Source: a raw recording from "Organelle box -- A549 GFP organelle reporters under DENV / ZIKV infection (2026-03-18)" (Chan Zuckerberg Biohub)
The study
Live A549 human lung adenocarcinoma cells, each well carrying one GFP-tagged organelle marker, were imaged in 3D every 6 hours on a spinning-disk confocal, with Dengue virus, with Zika virus, or uninfected (two wells). The collection lets organelles be compared across these conditions.

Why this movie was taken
It is one of 9 Dengue fields (well C6) with this marker; nobody chose it for what it shows, and it may be uneventful. Left: GFP-tagged RAB11A, a marker for recycling endosomes, as the archive's maximum projection, which may not span the cells' whole depth; gamma 0.7, brightest parts can saturate. Right: label-free phase of the same field, one plane, reconstructed from brightfield. Four frames, at 0, 6, 12 and 18 h after the first frame; filming began a few hours after virus was added, dose not given. 0.353 µm per pixel. No channel reports which cells are infected. Cells can move, divide or detach unseen between frames. Bleaching, drift and focus are uncorrected. Fields of one well may overlap and are not independent replicates.

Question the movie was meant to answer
In a well given Dengue virus, do the RAB11A signal, the cells' shape or their number change over 18 h, and how does this compare with uninfected wells?

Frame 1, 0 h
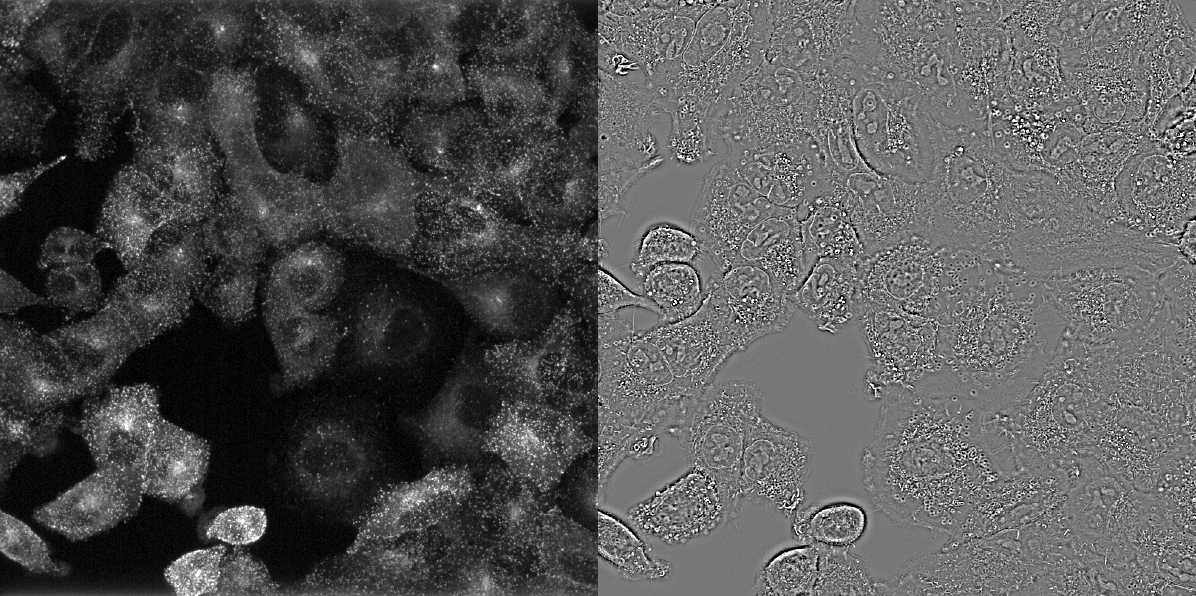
These A549 cells sort internalised membrane through recycling endosomes, where RAB11A, a small GTPase, recruits motor adaptors and tethers that carry receptors and adhesion proteins back to the plasma membrane. In many cell types these vesicles gather around the centrosome and exchange with a scattered peripheral pool along microtubules. That arrangement is visible here: many cells hold a bright RAB11A focus beside the nucleus, surrounded by dispersed puncta reaching the cell margins, so the recycling system looks organised. The haze between puncta is probably cytosolic RAB11A plus out-of-focus vesicles.

Tag level differs widely between neighbours. Several broad, flat cells bordering the gap have clear nuclei and granular cytoplasm in phase yet little RAB11A signal, probably from low expression and thinness; one frame cannot tie this to infection.

Dengue enters by endocytosis, replicates on remodelled ER and leaves through the secretory pathway, so it could disturb recycling directly or through general stress. The experiment asks whether that happens over 18 h. At this early stage most cells are spread and joined in a sheet with an open gap. A few compact, rounded cells at its edges could be dividing, newly divided or loosely attached; they are not evidence of viral damage.

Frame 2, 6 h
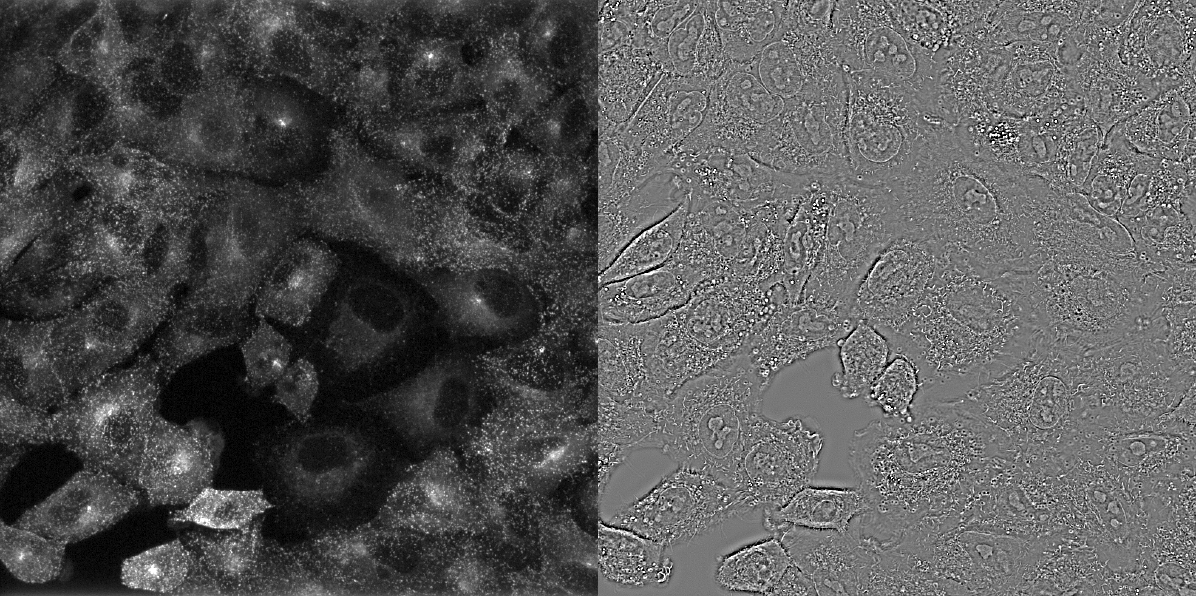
The A549 sheet is still growing and closing its gaps: over 6 h, bare substrate has fallen from about 8% of the field to 2-3%, leaving a smaller pocket. Migration, spreading and probably division together would do this. Recycling endosomes could help by returning adhesion proteins; in A549 cells the RAB11 effector RCP supports migration and maintains N-cadherin (PMC5739595), but no adhesion protein is labelled here.

The rounded cells of the first frame are re-attaching. Where two of them were pressed together in a side gap, two elongated, adherent cells with clear nuclei now lie side by side, as expected of a pair that had recently divided. The compact bright cell at another gap edge has flattened into an angular shape, which likewise argues against dying. Two small cells now sit side by side at the main pocket, where one larger cell lay below its neighbour; they are probably daughters, but the division itself fell between frames.

RAB11A keeps its juxtanuclear foci and scattered puncta. One dim cell's focus has become sharper and brighter, perhaps through tighter pericentrosomal clustering or a focus difference. The broad, low-signal cells remain attached with clear nuclei, so low signal has not led to loss. Nothing yet distinguishes a Dengue effect from ordinary growth.

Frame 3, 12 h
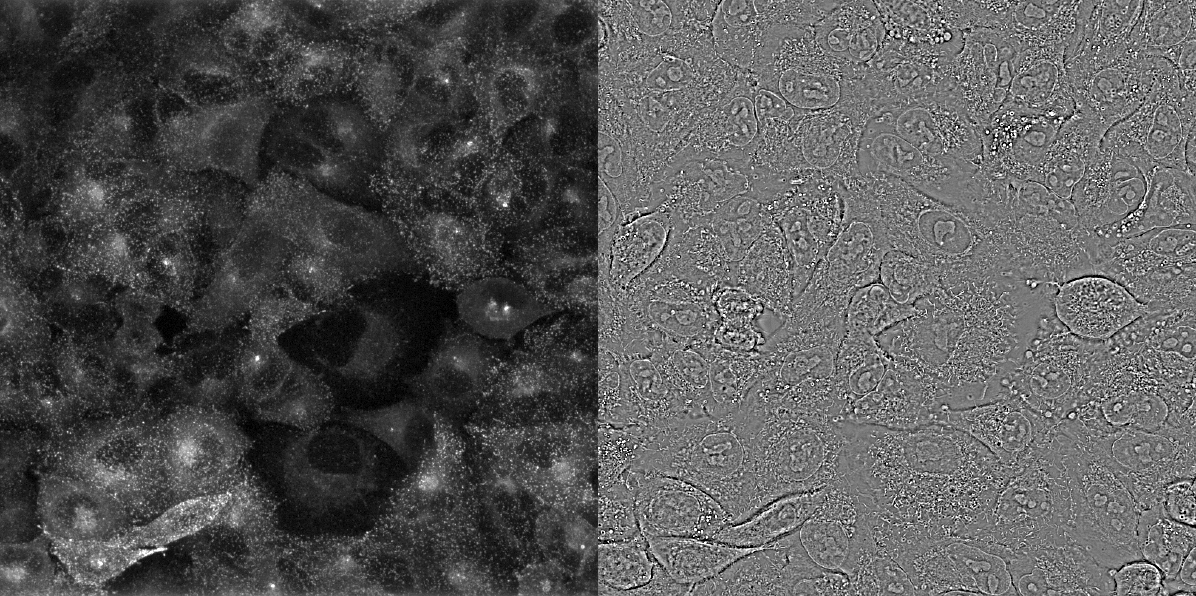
The A549 cells have almost finished sealing the sheet: the large pocket is filled and only a small hole remains, so they are still spreading and moving. The brightest RAB11A cell appears to have stretched into a spindle along its neighbours, supporting the view that it was not dying. The two small cells seen side by side at 6 h have flattened, each with a clear nucleus and its own RAB11A focus, as daughters would.

Division probably continues. A cell that at 6 h had one RAB11A focus beside a clear nucleus has drawn in to a thick lens with no distinct nuclear outline in phase and two foci about 5 µm apart. Beside them a zone that still excludes RAB11A has coarse phase texture, perhaps condensing chromosomes. This fits early mitosis, when duplicated centrosomes separate; RAB11 endosomes accompany mitotic centrosomes in HeLa cells (PMC8933627), but detachment or stress could also round the cell. The dim cell with the sharp 6 h focus appears replaced by two adjacent nuclei, each with a RAB11A focus, suggesting division or a binucleate cell.

Beside the remaining hole, a wrinkled, two-lobed body with weak RAB11A could be dying, or a late division. Elsewhere foci and puncta persist, and the low-signal cells stay attached, their faint haze now mostly on one side of the nucleus. No field-wide Dengue effect is evident.

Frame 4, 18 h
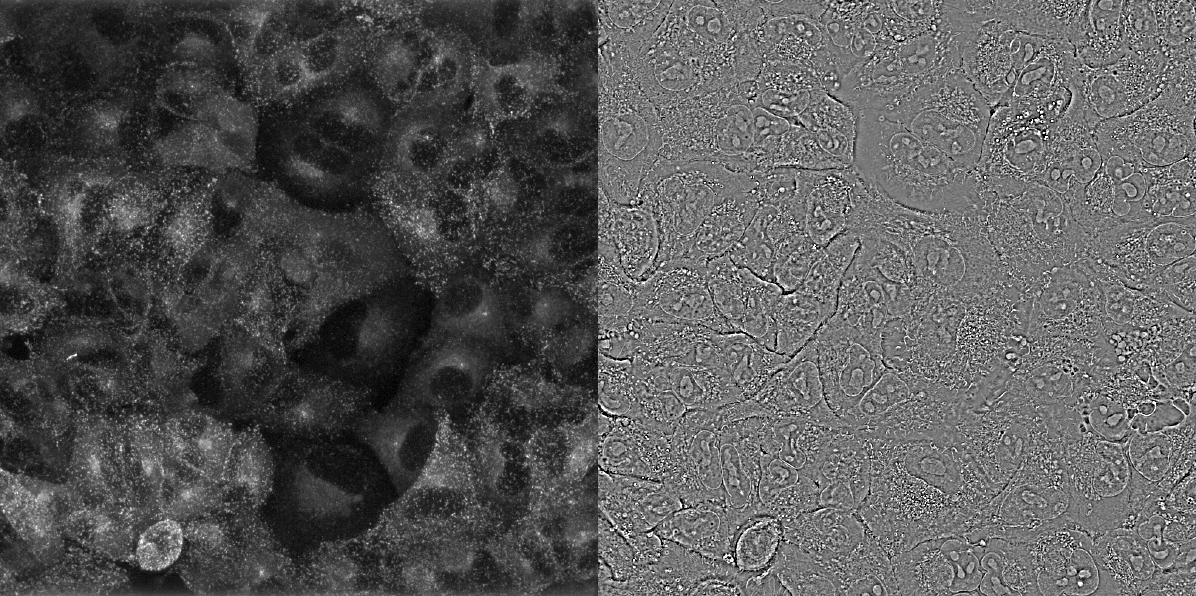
The A549 sheet is now nearly confluent, and its cells are packing together rather than spreading into open ground. In the group with bright RAB11A, a few broad cells have given way to several narrower ones with closely spaced nuclei and separate juxtanuclear foci, which suggests division plus crowding. The spindle cell there is no longer recognisable. A compact oval cell with RAB11A along its rim lies nearby, perhaps the same cell rounding up to divide or loosening its attachments.

The lens-shaped cell with two foci has gone. Where it and one dim neighbour lay, there are now three flat, dim cells, each with a clear nucleus and a single RAB11A focus: the neighbour below and probably two daughters above it. This strengthens the case for mitosis, although the division was not caught. The wrinkled body has also gone, through flattening or detachment. The dim cell with paired nuclei still encloses both within one smooth margin, with a patch of RAB11A on each outer side, now favouring binucleation.

Many RAB11A foci look softer: the brightest stand out about 30% less from their surroundings than at 0 h, through dispersal, crowding, bleaching or focus, while average signal over the cells has hardly changed. At one spot, smooth-edged, RAB11A-poor profiles like vacuoles or blebs lie among intact nuclei and could be local stress. Low-signal cells remain attached. Growth continues without evident widespread cell loss, and nothing here ties the softer foci to Dengue.

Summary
RAB11A helps recycling endosomes return internalised receptors and adhesion proteins to the plasma membrane. In these A549 cells it marks scattered vesicles and a focus beside many nuclei, probably around the centrosome. At 0 h the cells form a sheet with gaps covering about 8% of the field. By 6 h they have spread into most of this, at 12 h only a small hole remains, and by 18 h they are nearly confluent and many are narrower. Rounded cells at 0 h mostly flatten by 6 h. Small paired cells at 6 h that spread by 12 h, and a thick cell with two RAB11A foci at 12 h that two flat, single-focus cells appear to replace by 18 h, support division, although none was captured directly. The juxtanuclear and dispersed pools persist, but foci look softer at 18 h. Broad, low-signal cells stay attached, so weak label does not by itself mark dying cells. Some compact cells have unresolved fates.

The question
In this Dengue-well field, cover and number rise: about 45 nuclei could be marked by eye at 0 h and about 75 at 18 h, an approximate rise because faint nuclei in thin cells were missed at 0 h. Cells go from spread at free edges to packed, without widespread rounding or loss; a cluster of vacuole-like profiles at 18 h could be local damage. The RAB11A pattern persists and its mean level over the cells falls only about 5%, while the contrast of the brightest foci falls about 30%.

Three uninfected fields from two wells behave similarly. Their gaps also close, from about a third or a quarter of the field to under 5%, and lens-shaped or rounded cells appear there too. RAB11A mean falls 14-21%, and focus contrast falls about 35%, 20% and 5%. Two other Dengue fields, also filling in, show no such loss of focus contrast. The softening is therefore neither specific to Dengue nor consistent within its well. No Dengue effect is evident, but with one infected well, different starting densities, uncorrected bleaching and focus, and infected cells unidentified, a modest effect or one confined to infected cells is not excluded.

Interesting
1. A dim cell with one nucleus and a sharp RAB11A focus at 6 h occupies the place where one smooth margin encloses two nuclei at 12 and 18 h. Cytokinesis may have failed; losing RAB11A or RAB11B raises binucleation in HeLa cells (PMC12395799). Binucleation is fairly likely, its cause unknown, and fusion is possible; multinucleate-looking cells also occur in the uninfected wells. Imaging every few minutes with membrane and DNA labels, in both conditions, would test this.

2. One broad, low-signal cell by the gap has RAB11A haze and phase granules around its nucleus at 0 h, but compacted to one side at 18 h; its neighbour shows a similar one-sided patch. Flaviviruses can gather ER beside the nucleus (PMC10754076), but dim cells in an uninfected well also hold haze on one side, so polarisation, organelle clustering or autofluorescence may suffice; confidence in a viral cause is low. Staining for Dengue NS3 or double-stranded RNA, with ER and lysosome markers, would separate these.

3. The thick cell's two foci, about 5 µm apart at 12 h, and the three dim cells found at 18 h where it and one neighbour had been, suggest recycling endosomes following separating centrosomes into mitosis. Confidence is moderate to good; γ-tubulin and DNA labels with rapid imaging would test it.

